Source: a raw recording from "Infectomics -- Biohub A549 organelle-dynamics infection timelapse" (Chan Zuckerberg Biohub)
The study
The archive films live A549 human lung adenocarcinoma cells carrying fluorescent reporters, in 3D over time, on a combined label-free and light-sheet microscope (Mantis). With this marker pair there are three conditions, each with 81 fields from one well: uninfected (B2), Dengue virus at MOI 5 (B3) and Zika virus at MOI 5 (B4).

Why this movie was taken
It is one of the Zika fields in a systematic collection; it was not chosen for what it shows and may be uneventful. Left panel: fluorescence, green = CAAX-mScarlet (plasma membrane), magenta = H2B-IFP (nucleus). Right panel: label-free phase of the same field, one plane. No channel reports which cells are infected. There are 11 frames, 120 min apart, from 5 h to 25 h after infection (taking the archive's 'hours post perturbation' as the first frame); 0.260 µm per pixel. Fluorescence is a projection that may not span the cells' whole depth, shown at fixed contrast with gamma 0.7; the brightest parts can saturate. Bleaching, drift and focus are not corrected. Fields of one well can overlap, so they are not independent replicates.

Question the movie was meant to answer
What, if anything, changes in the cells' shape, membrane, nuclei and number between 5 h and 25 h after Zika virus was added, and does it differ from uninfected or Dengue wells?

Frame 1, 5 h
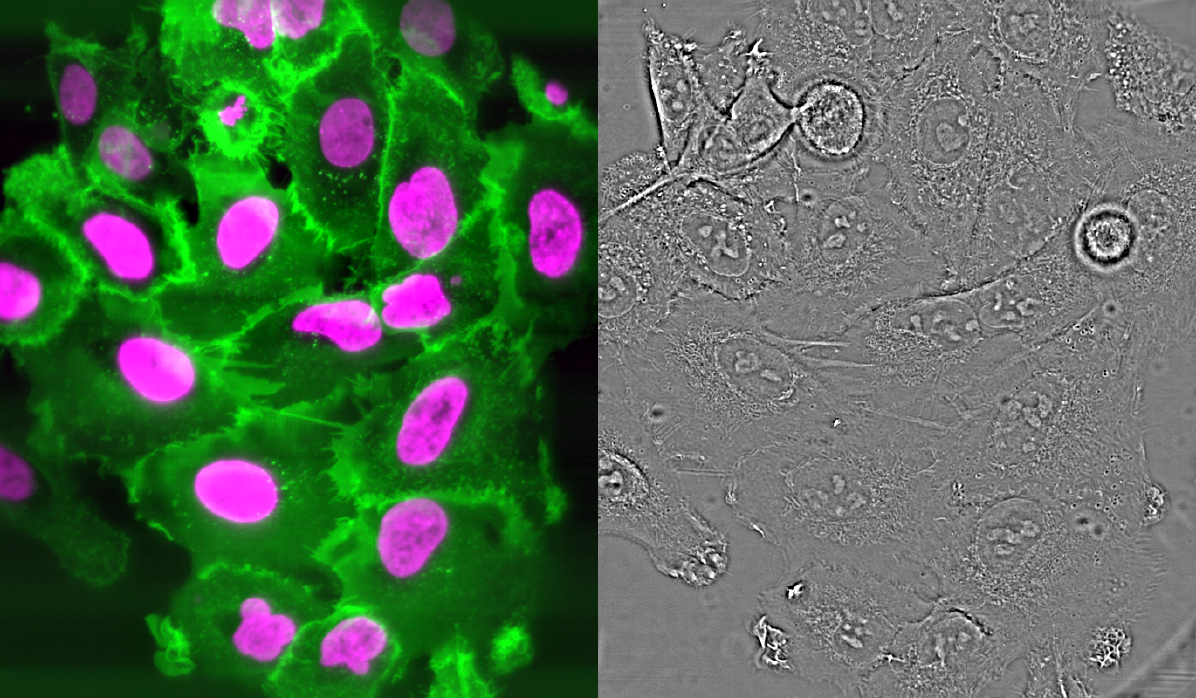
These are A549 cells, a lung adenocarcinoma line that spreads into a loose epithelial sheet, divides and migrates. CAAX-mScarlet is lipid-anchored mainly to the plasma membrane, so it reports edges, ruffles and protrusions; H2B-IFP sits in nucleosomes and reports chromatin. Zika is known to enter by endocytosis and copy its RNA on remodelled ER membranes, which neither marker labels. The experiment can therefore catch only downstream effects, such as rounding, blebbing, vacuoles, chromatin collapse or lost division. At 5 h, infected cells would probably be only beginning replication.

The sheet looks healthy so far. Most cells lie flat, with filopodia and ruffles where their borders meet or overlap, and phase shows smooth-contoured nuclei with prominent nucleoli, consistent with active ribosome production. One cell near the top is in mitosis: it has rounded up, its chromosomes are condensed into an irregular, plate-like mass, and its membrane is spiky, probably with retraction fibres. A smaller round body in phase lacks a matching H2B signal and may be a detached cell or remnant. A few nuclei are lobed, and one may have a micronucleus; aneuploid A549 cells often show this without virus. H2B brightness varies widely, probably reflecting reporter expression. Nothing here identifies an infected cell.

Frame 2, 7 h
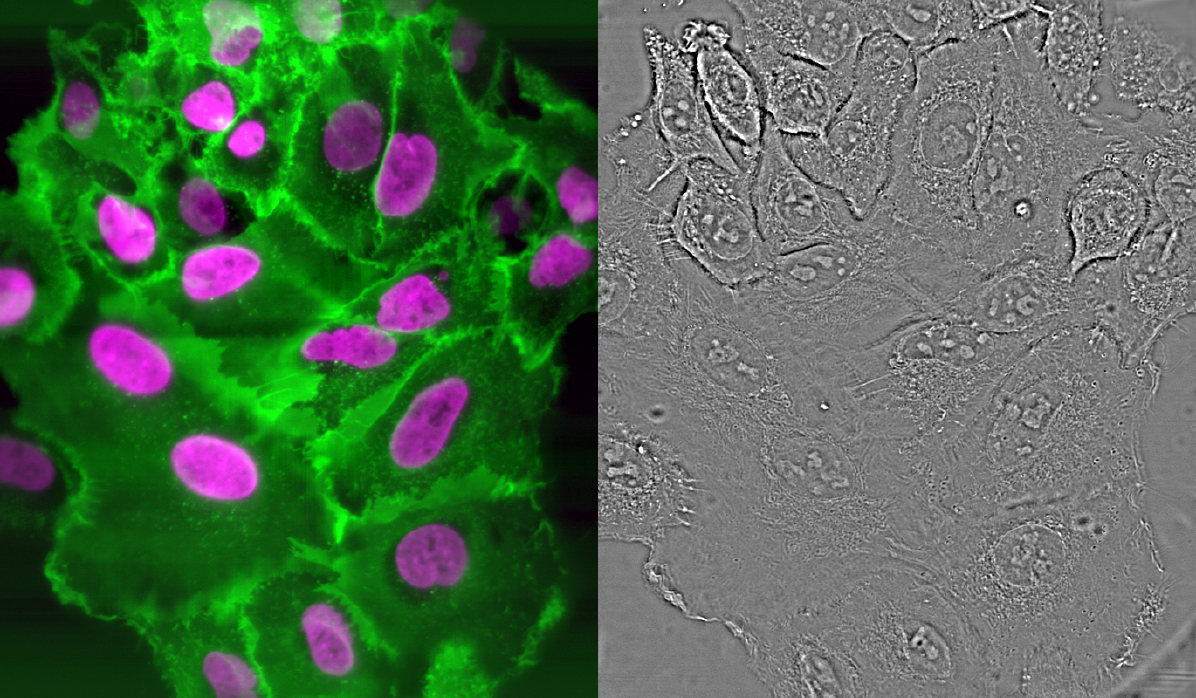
The mitotic cell has most likely completed division: its condensed chromosomes are gone, and two smooth, bright H2B nuclei, one clearly smaller, lie about 12 µm apart where it was, with nucleoli visible in phase. Anaphase was not caught, but the pairing fits daughters rebuilding their nuclei, so mitotic exit was not blocked by 7 h.

The large cell at the lower left has pushed a broad lamella into bare substrate, its ruffled edge probably driven by Arp2/3 actin polymerisation, while its neighbour has withdrawn its process. At 5 h a ruffled CAAX edge separated this cell's nucleus from the bright one above it; now no border lies between the two nuclei. Either one cell has slid its edge past the other or the two have fused.

The round body near the right edge may be a living cell: a compact cell with dim H2B now sits there, although one could have crawled in. H2B has dimmed by roughly a third in bright nuclei, as it does over the same interval in uninfected fields, so bleaching or imaging is likelier than virus. Nothing here is recognisably viral.

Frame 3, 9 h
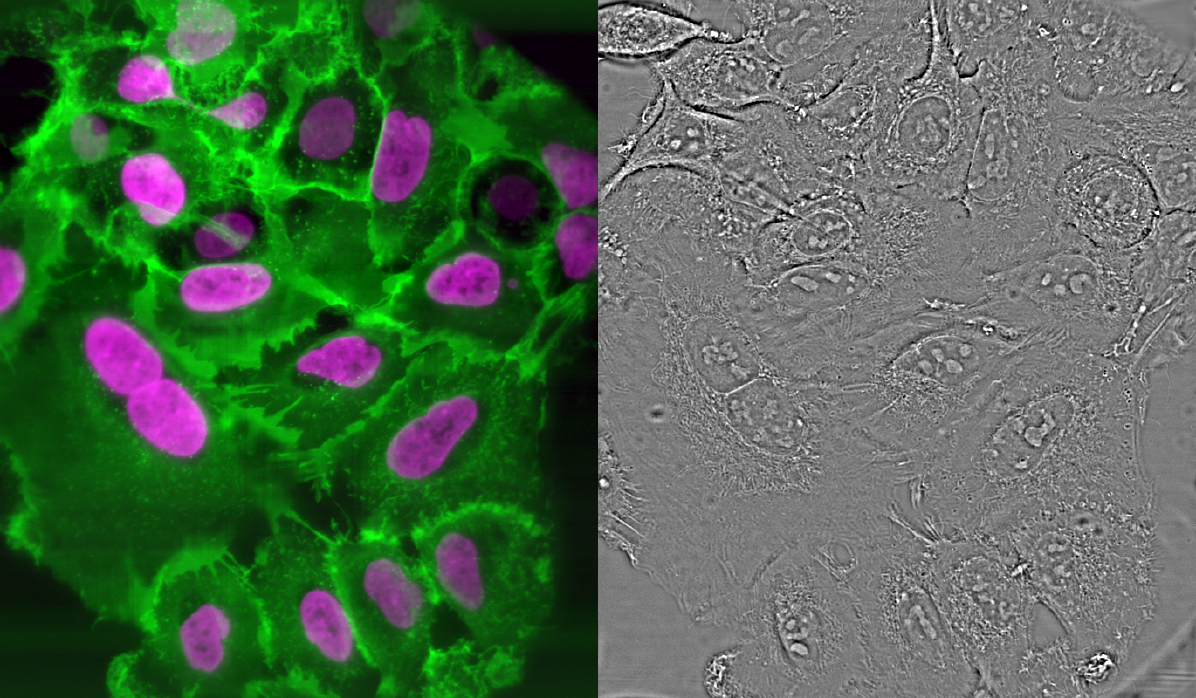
The pair from the earlier mitosis has not fully separated. Their nuclei, now about 26 µm apart, are drawn into teardrops pointing at each other, and a continuous H2B strand joins them: a chromatin bridge, left when sister chromosomes fail to disjoin. Such bridges are known to arise without virus, and aneuploid A549 cells are prone to segregation errors.

Near the lower right, the cell with a notched nucleus has probably divided: two smaller nuclei lie about 18 µm apart, with a CAAX border between them, a refractile spot in phase that may be a midbody, and together about the parent's total H2B. Mitosis itself fell between frames.

The large spreading cell now looks binucleate: its two nuclei touch inside one shared granular zone, with only a faint line between them. Because a CAAX edge separated them at 5 h, failed cytokinesis is unlikely; cell fusion, or one cell lying under another, fits better, and neither is specific to Zika.

The two lobed nuclei have moved apart, and the likely micronucleus stays with one. The compact, H2B-dim cell is spreading. I see no clear cytopathic effect.

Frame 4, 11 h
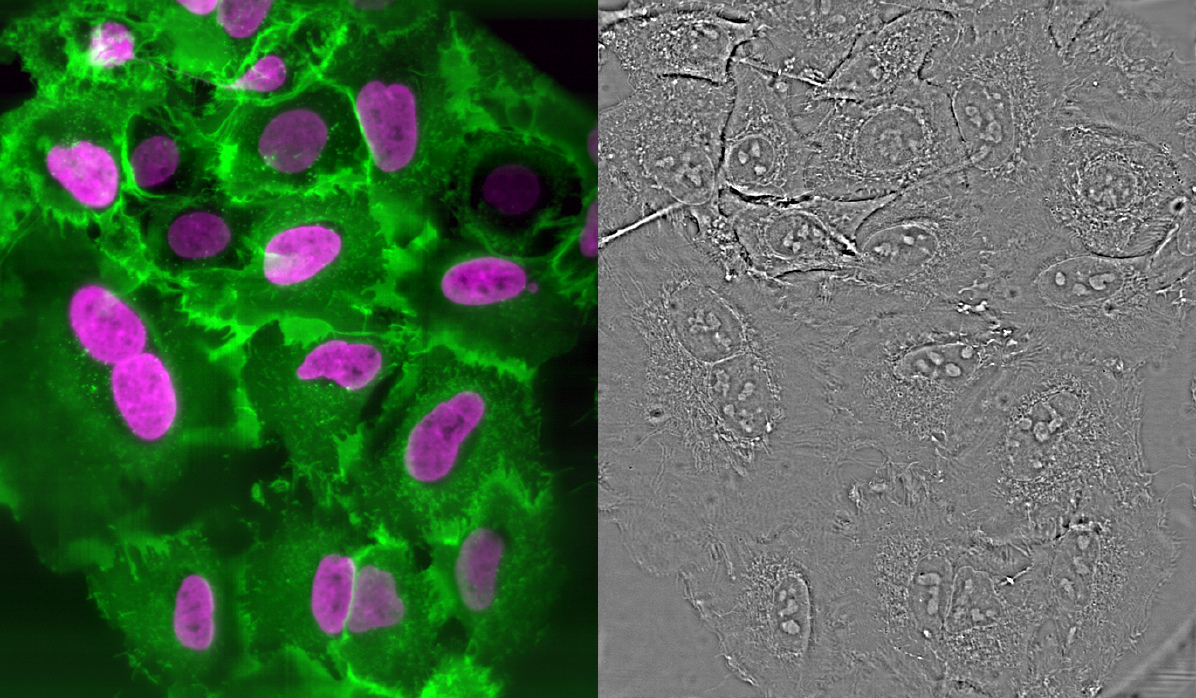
The sheet is rearranging, and the chromatin bridge stretches with it. The two joined daughters have moved to about 40 µm apart, yet a taut, thin H2B thread still links their tapered nuclei, so migration is pulling on unseparated DNA. In other cells actomyosin tension eventually snaps such bridges, about 10 h after mitosis on median (PMC7347108). The other probable daughters, at the lower right, have separated from about 18 to 28 µm. One now presses against an older neighbour, with a CAAX border between their nuclei. The large cell's paired nuclei have turned slightly together, still with only a faint line between them, which strengthens the binucleate reading.

Nuclear shape is partly reversible. The lobed nucleus beside the likely micronucleus has become a smooth oval, so cytoskeletal forces were probably shaping it. The central nucleus has instead become more indented, with CAAX puncta, possibly endosomes or Golgi, near its hollow. Zika builds perinuclear ER replication compartments that could push, but in other cells these rise sharply only from about 16 h (PMC10754076); crowding or a centrosome could do the same. No cell shows clear death or chromatin collapse.

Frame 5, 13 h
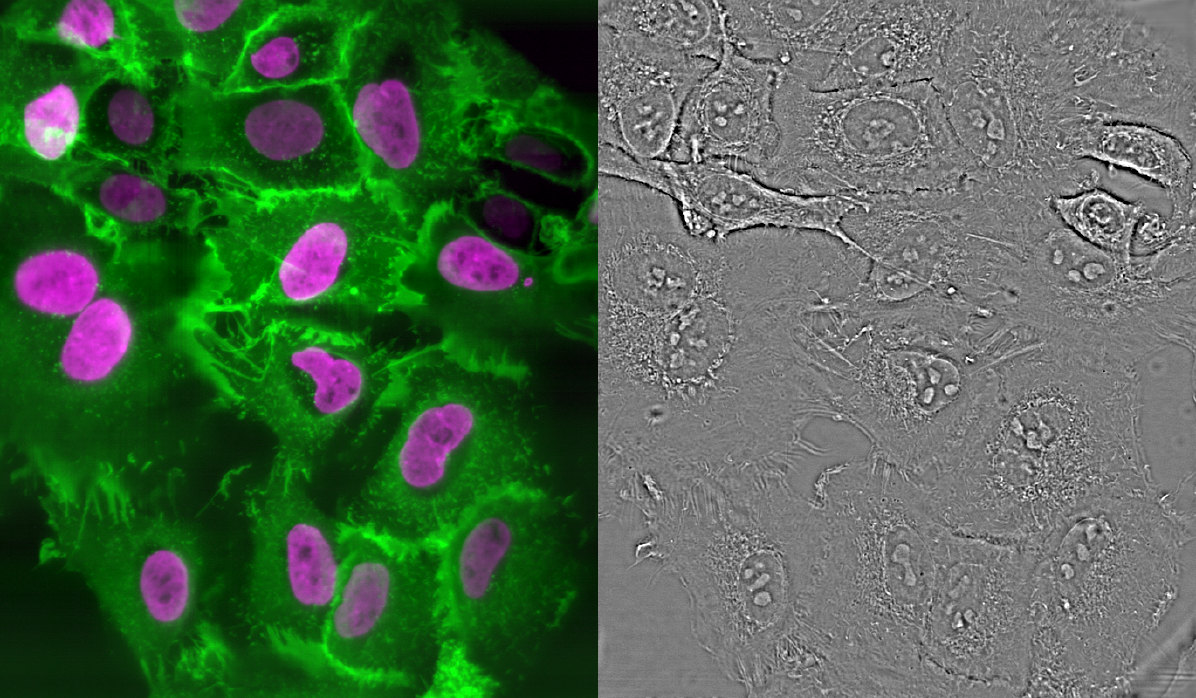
The sheet keeps migrating, and the compact, H2B-dim cell at the right has probably divided: two similarly dim, smaller nuclei now sit in neighbouring compact cells with a gap between them, together holding about as much H2B as the parent did. At 11 h its nucleus was in interphase with visible nucleoli, so mitosis fitted within two hours. The chromatin bridge is still stretching: the joined daughters are now about 50 µm apart, with faint H2B threads trailing from their nuclei toward each other.

The large cell's two nuclei have turned and travelled together about 18 µm inside one granular zone, further supporting the binucleate reading. At its contact with the central cell, fine CAAX strands have appeared, probably retraction fibres left as overlapping lamellae pulled apart.

The central nucleus has deepened into a kidney shape, its hollow now facing granular cytoplasm, and the nucleus below and to its right has developed a deeper cleft. Expanding Zika replication zones could push like this, but so could the centrosome, Golgi or actomyosin tension. Chromatin stays uncollapsed and nucleoli persist, so no clear cytopathic effect has emerged.

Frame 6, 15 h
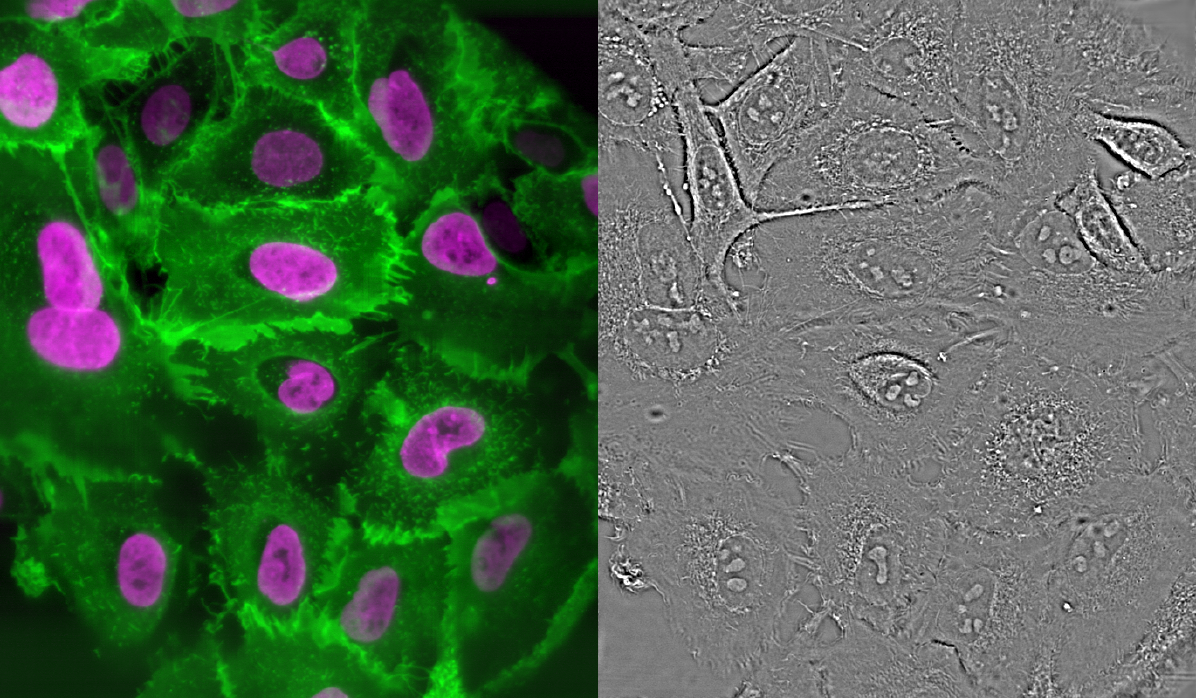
The clearest change is in the central cell, whose body seems to have drawn together and thickened. Its kidney-shaped nucleus is now small, compact and cleft, pushed to one side of an oval zone that largely excludes CAAX, and phase gives this region a sharp, eye-shaped outline. H2B has not brightened markedly and nucleoli persist, which argues against pyknosis. A swelling ER replication zone could displace the nucleus this way, but uninfected A549 cells in this dataset also form kidney-shaped nuclei with a sharp phase outline and granules packed in the hollow, so virus is not needed; a centrosome, Golgi or local contraction would do. The cell below and to its right has kept its kidney-shaped nucleus, with coarse granules gathered around it.

Elsewhere, motility continues. The cell above has spread, its ruffled edge now where the CAAX strands were. The spindle-shaped cell has turned upright, and beside it the large cell's upper nucleus has narrowed and presses onto its partner, probably from crowding. A thin H2B thread still trails from the compact bridge daughter near the top. I see no mitosis or death.

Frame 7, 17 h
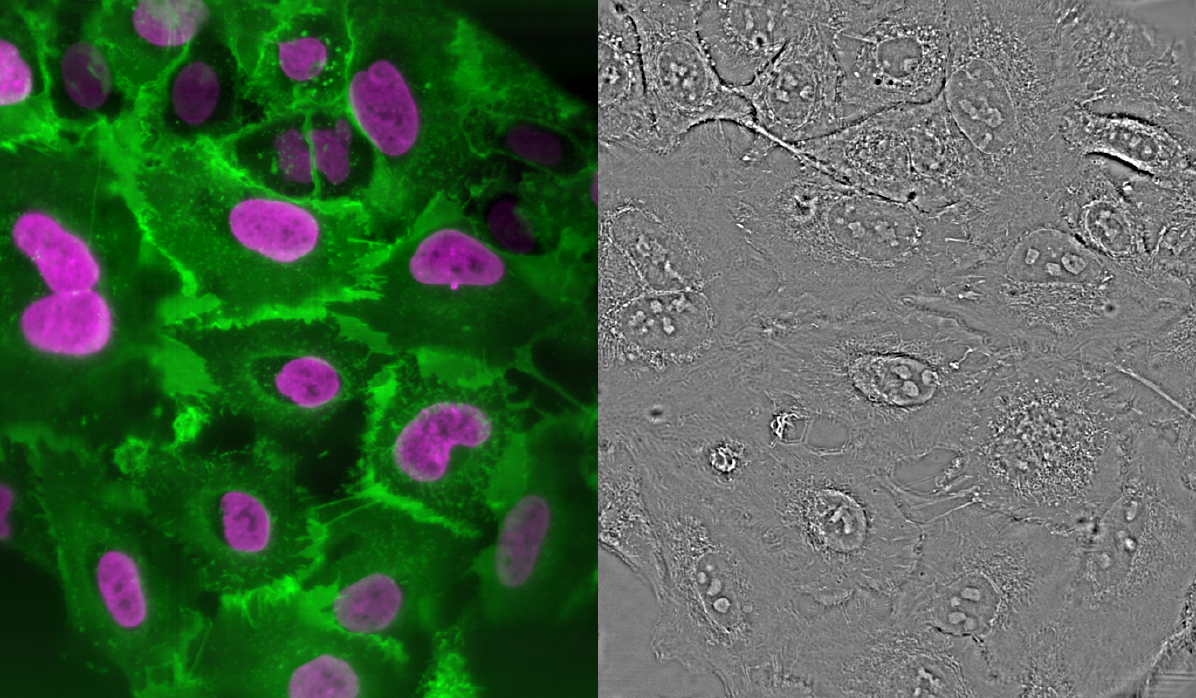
The upper cell has almost certainly divided within these two hours. Its single large, H2B-dim nucleus is replaced by two smaller, similarly dim nuclei with irregular outlines, and a new, straight CAAX border runs between them. This is the movie's clearest division, showing that at least this cell, of unknown infection status, could finish mitosis and cytokinesis.

The spindle-shaped cell has withdrawn upward, and lamellae from the large binucleate cell and its neighbour have closed the gap it left, a normal motile response.

The central cell's nucleus has filled out into a nearly smooth oval and its CAAX-poor zone has narrowed, so the earlier indentation was at least partly reversible, weakening a steadily expanding viral compartment as its cause. Below it, however, another cell now has a smaller, notched nucleus beside a dark crescent and a sharp phase outline, perhaps the same transient thickening.

Two refractile, CAAX-positive bodies lack H2B; they are probably membrane fragments of unknown origin. No nucleus looks pyknotic.

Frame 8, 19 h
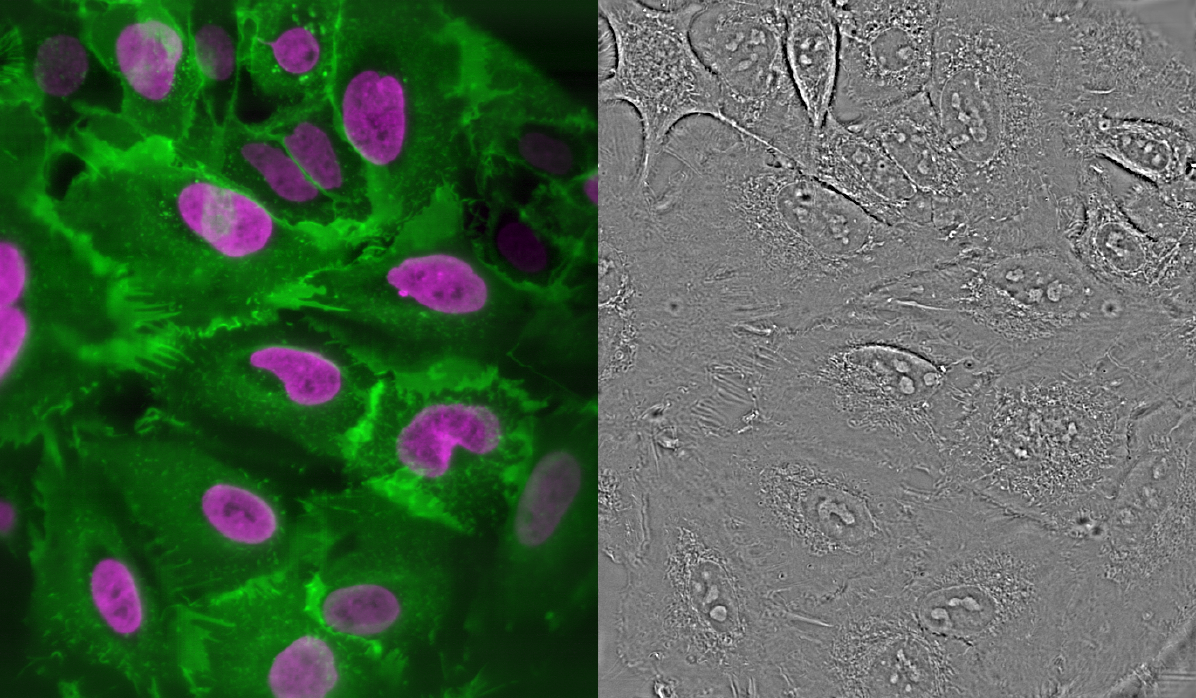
The sheet is still migrating, and several nuclear deformations are reversing. The large cell's two nuclei have travelled together about 20 µm toward the field edge, while neighbouring nuclei moved by different amounts, so stage drift alone cannot explain it. Tapering CAAX fingers now mark its opposite side, probably retraction fibres left by a withdrawing rear.

The new daughters' nuclei have smoothed and elongated on either side of their intact CAAX border, as expected for nuclei re-forming in early G1, confirming the division. Below the central cell, the notched nucleus has become a smooth oval and its sharp phase outline has gone, supporting transient thickening. The central nucleus has indented again into a comma, so it is fluctuating. The kidney-shaped nucleus to its lower right remains deeply cleft, still amid coarse granules; that persistence would suit a replication zone, but also a centrosome or Golgi.

The compact bridge daughter near the top still has a pointed nucleus with an H2B tail, so the old bridge, or its broken stub, persists. The CAAX patch over the upper cell's nucleus is probably a membrane fold or overlying lamella. I see no pyknosis or death.

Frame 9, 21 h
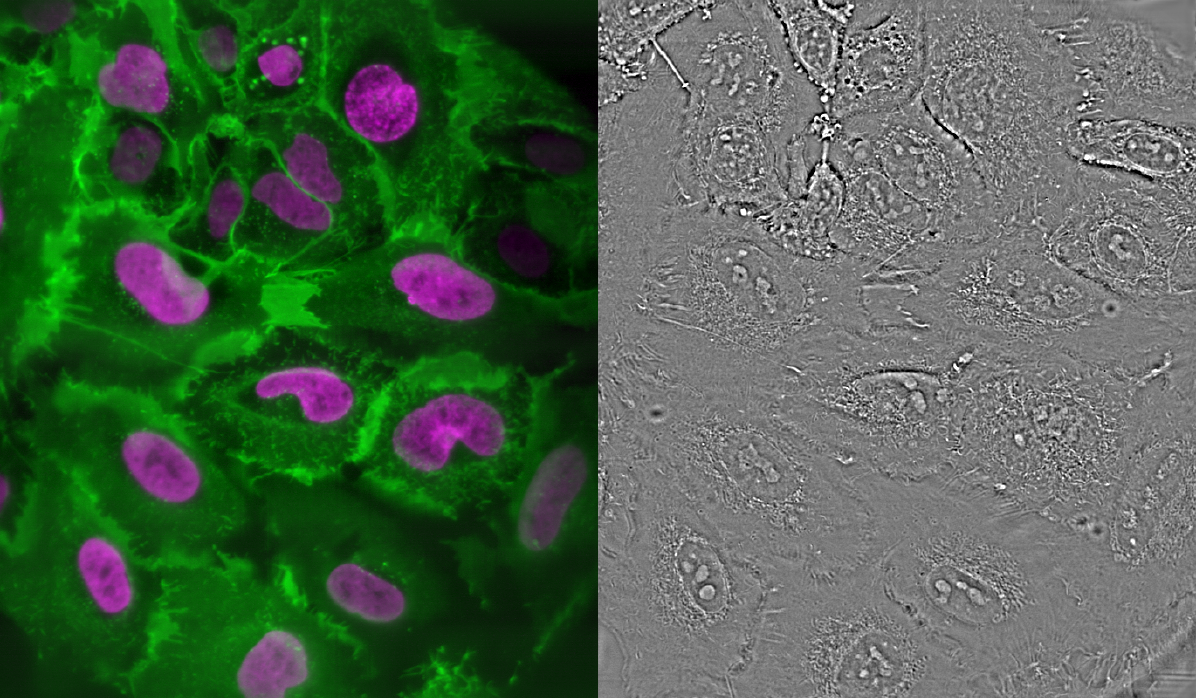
The cell beside the recent daughters is probably entering mitosis. Its oval nucleus has rounded, H2B has become coarse and patchy, and nucleoli are harder to see in phase, as expected when chromatin condenses in prophase. The cell remains spread, so rounding has not begun.

A second dim, narrow nucleus now lies about 42 µm below that of the spindle-shaped cell, and a thin phase strand carrying a refractile, CAAX-positive clump joins the two compact cells. It resembles a late cytokinetic bridge, but the two nuclei together hold nearly twice the H2B the spindle cell had at 19 h, whereas the clear divisions here roughly conserved it. A neighbour crawling in and leaving a membrane tether is therefore likelier; another dim nucleus has also appeared nearby.

The compact bridge daughter at the top now has bright CAAX bodies and dark, round perinuclear spots in phase, possibly fluid-filled vacuoles.

The binucleate cell has almost left the field. The cell that lay beside it has moved its nucleus about 24 µm, bent near an overlying CAAX fold, probably by local mechanical stress. The central nucleus is more deeply curved, and its lower-right neighbour's cleft persists, now broader. Neither identifies infection, and I see no clear death.

